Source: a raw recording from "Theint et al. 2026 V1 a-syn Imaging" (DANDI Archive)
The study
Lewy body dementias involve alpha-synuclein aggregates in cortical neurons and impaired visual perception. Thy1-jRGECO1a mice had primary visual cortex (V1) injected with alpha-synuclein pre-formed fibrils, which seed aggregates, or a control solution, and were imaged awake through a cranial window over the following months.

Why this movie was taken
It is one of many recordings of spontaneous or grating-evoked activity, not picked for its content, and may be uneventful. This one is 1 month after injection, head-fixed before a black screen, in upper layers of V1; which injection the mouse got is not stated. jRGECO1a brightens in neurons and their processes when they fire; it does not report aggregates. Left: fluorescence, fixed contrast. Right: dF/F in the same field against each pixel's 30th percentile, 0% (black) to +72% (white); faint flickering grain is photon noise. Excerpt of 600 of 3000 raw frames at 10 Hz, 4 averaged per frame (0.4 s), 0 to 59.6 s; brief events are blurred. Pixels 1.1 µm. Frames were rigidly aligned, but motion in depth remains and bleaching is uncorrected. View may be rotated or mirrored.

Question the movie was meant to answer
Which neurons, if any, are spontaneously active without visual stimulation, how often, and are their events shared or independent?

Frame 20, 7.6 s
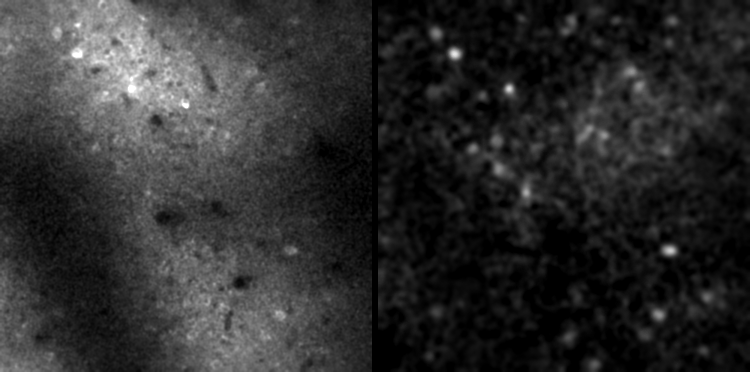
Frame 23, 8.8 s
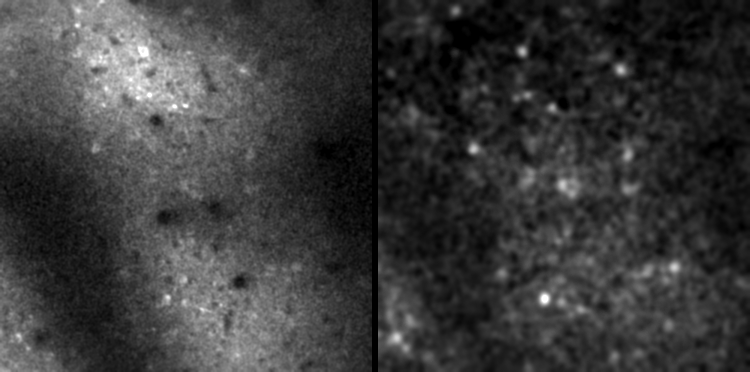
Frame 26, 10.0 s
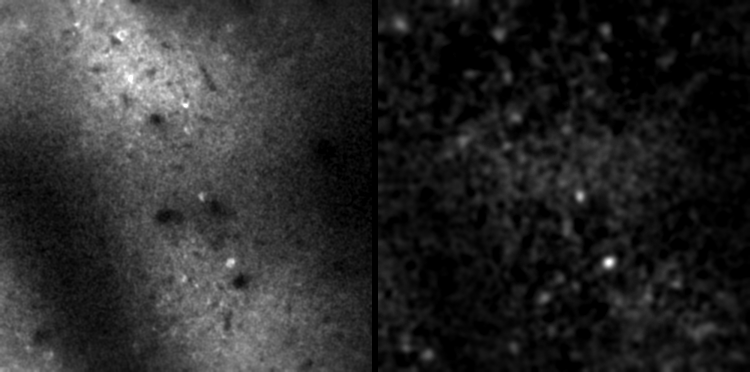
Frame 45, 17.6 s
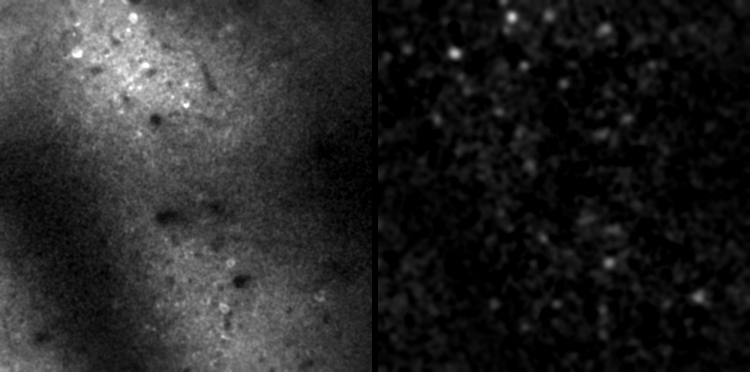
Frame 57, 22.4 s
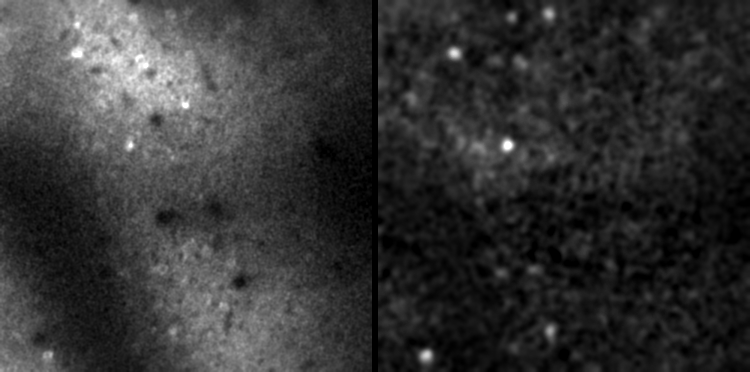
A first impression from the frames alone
The recurring trio seems to appear a fourth time, at 7.6 s, sometimes with a fourth member. The summary lists co-activation at 1.6, 49.2 and 59.2 s and says one cell fired alone at 7.6 s. In the 7.6 s close-up, the upper-left and middle members are both bright and the far-right position is faintly raised. A weaker spot left of the middle cell is bright at 1.6 s and faint at 7.6 and 49.2 s. Recurrence of one spatial pattern about 40 s apart suggests an ensemble more than one coincidence does. At 7.6 s the far-right position sits in a patch of raised neuropil, so that member is uncertain.

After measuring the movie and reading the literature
A few neurons fire together repeatedly at rest
In one mouse facing a black screen, four of 83 detected visual cortex cells lit up together in three separate episodes within a minute, including the one the first reader suspected at 7.6 s, but similar groups appeared in all four other movies opened, and movement in depth may help shape which cells are seen.

What speaks against a special ensemble comes first. The strongest pair does not survive correction for all pairs among 83 cells (p 0.23), the group is absent in the middle third of the clip, and the trio the reader named is no more striking than many triples in shuffled data.

The observation itself holds. At 7.6 s, with local neuropil subtracted, the doubtful far-right cell rises from 4% to 33% above baseline for one frame and falls to 8%. The rise is a compact soma-sized spot where the cell sits in its stronger events. The middle cell and the fourth member peak in the same frame. The fourth is strong at 1.6 s, weak at 7.6 and 49.2 s, and near background at 59.2 s.

The grouping needs revising. The upper-left cell is active in 63 of 150 frames and is weakly tied to the rest. A tighter set is the middle, far-right and fourth cells plus one near the top right. These four of 83 are above threshold together in three episodes, near 1.6, 7.6 and 49 s. As a set they are tighter than the best quartet in shuffled data, raw and texture-corrected, but only marginally after slow changes are filtered out (p 0.05). Much of the link rests on few events: without the three listed episodes, right-4th falls to 0.17.

Movement in depth is the chief rival and is not excluded. Brightening of the far-right and fourth cells tracks frames whose texture stands apart more than in 97-99% of other cells, the 7.6 s frame is one of those, and the episodes share one side of the main texture change. Yet co-firing persists within one texture state, without the odd frames and with their score regressed out. Single-frame events suit this indicator, whose half-decay in these mouse lines is 110-180 ms. I infer shared firing at about 60%, with depth probably deciding which members are visible. Averaging into 0.4 s frames may also make near-coincident events look simultaneous.

Such groups are ordinary here: 4 of 4 other movies opened contain a quartet beyond the same null. This group could not be followed, because the other movies of this mouse show another field. Recurring spontaneous ensembles in awake mouse visual cortex are well described (PMC8376248), which leaves nothing new in kind.

The source paper could not be opened, the injection is unknown, and the file holds no behaviour. Cause, tuning, connectivity and any link to alpha-synuclein are untested.

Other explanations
1. Motion in depth. Sole cause about 20%; as a gate on which members are seen about 45%. For: mid follows texture component 1 at r 0.60, 4th 0.36; the key frames all lie on its positive side and the group vanishes in frames 51-100; frames 20 and 103 are both in the 3% most odd-one-out frames, and frame 20 has 8 single-frame blips against a median of 3; blips of right (r 0.25) and 4th (0.20) track that oddness more than 99% and 97% of other cells; frames 5 and 20, and 124 and 149, resemble each other in texture (0.66, 0.67; 95th percentile 0.66) and in the rest of the population (0.34, 0.33; 95th percentile 0.23). Against: odd frames hold no excess of large blips in other cells (r -0.16), blip and texture changes at frames 20 and 103 are unrelated (0.03, 0.017); texture-matched frames show lower median activity in right (7-19% against 32-118%) for all four key frames, although UL at frame 149 and TR at frame 20 hardly differ; correlations survive the corrections above.
2. Chance after selection by eye. About 55% for the trio including UL as a unit, about 15% for the quartet. For: corrected pair p 0.23, trio rank. Against: 28 pairs exceed r 0.5 where shuffles give 4 (95% 8), and the quartet test.
3. Neuropil at 7.6 s, about 5%: ring-subtracted rise and compact shape speak against it.
4. Shared running, whisking or arousal drive on a subset, about 30% as the source of real co-firing, compatible with the best explanation. Population mean z is 0.83, 0.41, -0.68 and 1.08 at the four frames. Untestable here.

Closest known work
Nearest: PMC8376248 (opened): ensembles of L2/3 neurons in awake mouse visual cortex, found in 5 min of spontaneous activity by circular-shift coactivation tests, many stable for weeks. Same: area, state, recurring coactive groups, null. Different: GCaMP6, blue screen, multiplane, full recordings. Left as new: nothing in kind; only one more example, with jRGECO1a, in a mouse of unknown treatment.
PMC8643497 (opened): striatal fibril seeding, S1 two-photon in awake mice; pairwise correlation raised during whisking, not at rest. Different: region, age, averages only.
PMC6181368 (opened): Thy1-jRGECO1a lines, half-decay 110-180 ms; supports a one-frame event.
PMC7318612 (abstract only): z-motion artefacts in awake two-photon imaging; the relevant rival.

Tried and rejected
- Fast fall after frame 20 (ratios 0.15-0.38 for mid, right and 4th, against 0.7-0.9 after frames 124 and 149) as proof of a focus jump: rejected, because published half-decay is shorter than a frame and equally fast falls follow other peaks.
- Residual lateral shift: rejected, maximum 0.1 px.
- Trio as a uniquely significant triple: rejected. The triples mid-right-4th and mid-right-TR also miss the all-triples limit in raw traces (9.0 and 8.7 against 11.2). After high-pass 9.7 passes 9.2 but 6.1 does not; after texture removal both pass (8.7 and 8.8 against 7.8).
- First texture run failed on a library argument and was repeated.
- Limits: texture components may contain neuropil activity, so they are an imperfect depth measure; circular shifts break shared slow drift, so p values are generous.
- Processing: averaging four raw frames makes events up to 0.4 s apart look simultaneous and hides their order; the 60 s excerpt limits the number of episodes; the 30th-percentile baseline and 8-bit clipping affect amplitudes. None would by itself brighten separate somata repeatedly. The single imaging plane, with uncorrected motion in depth, could in part.

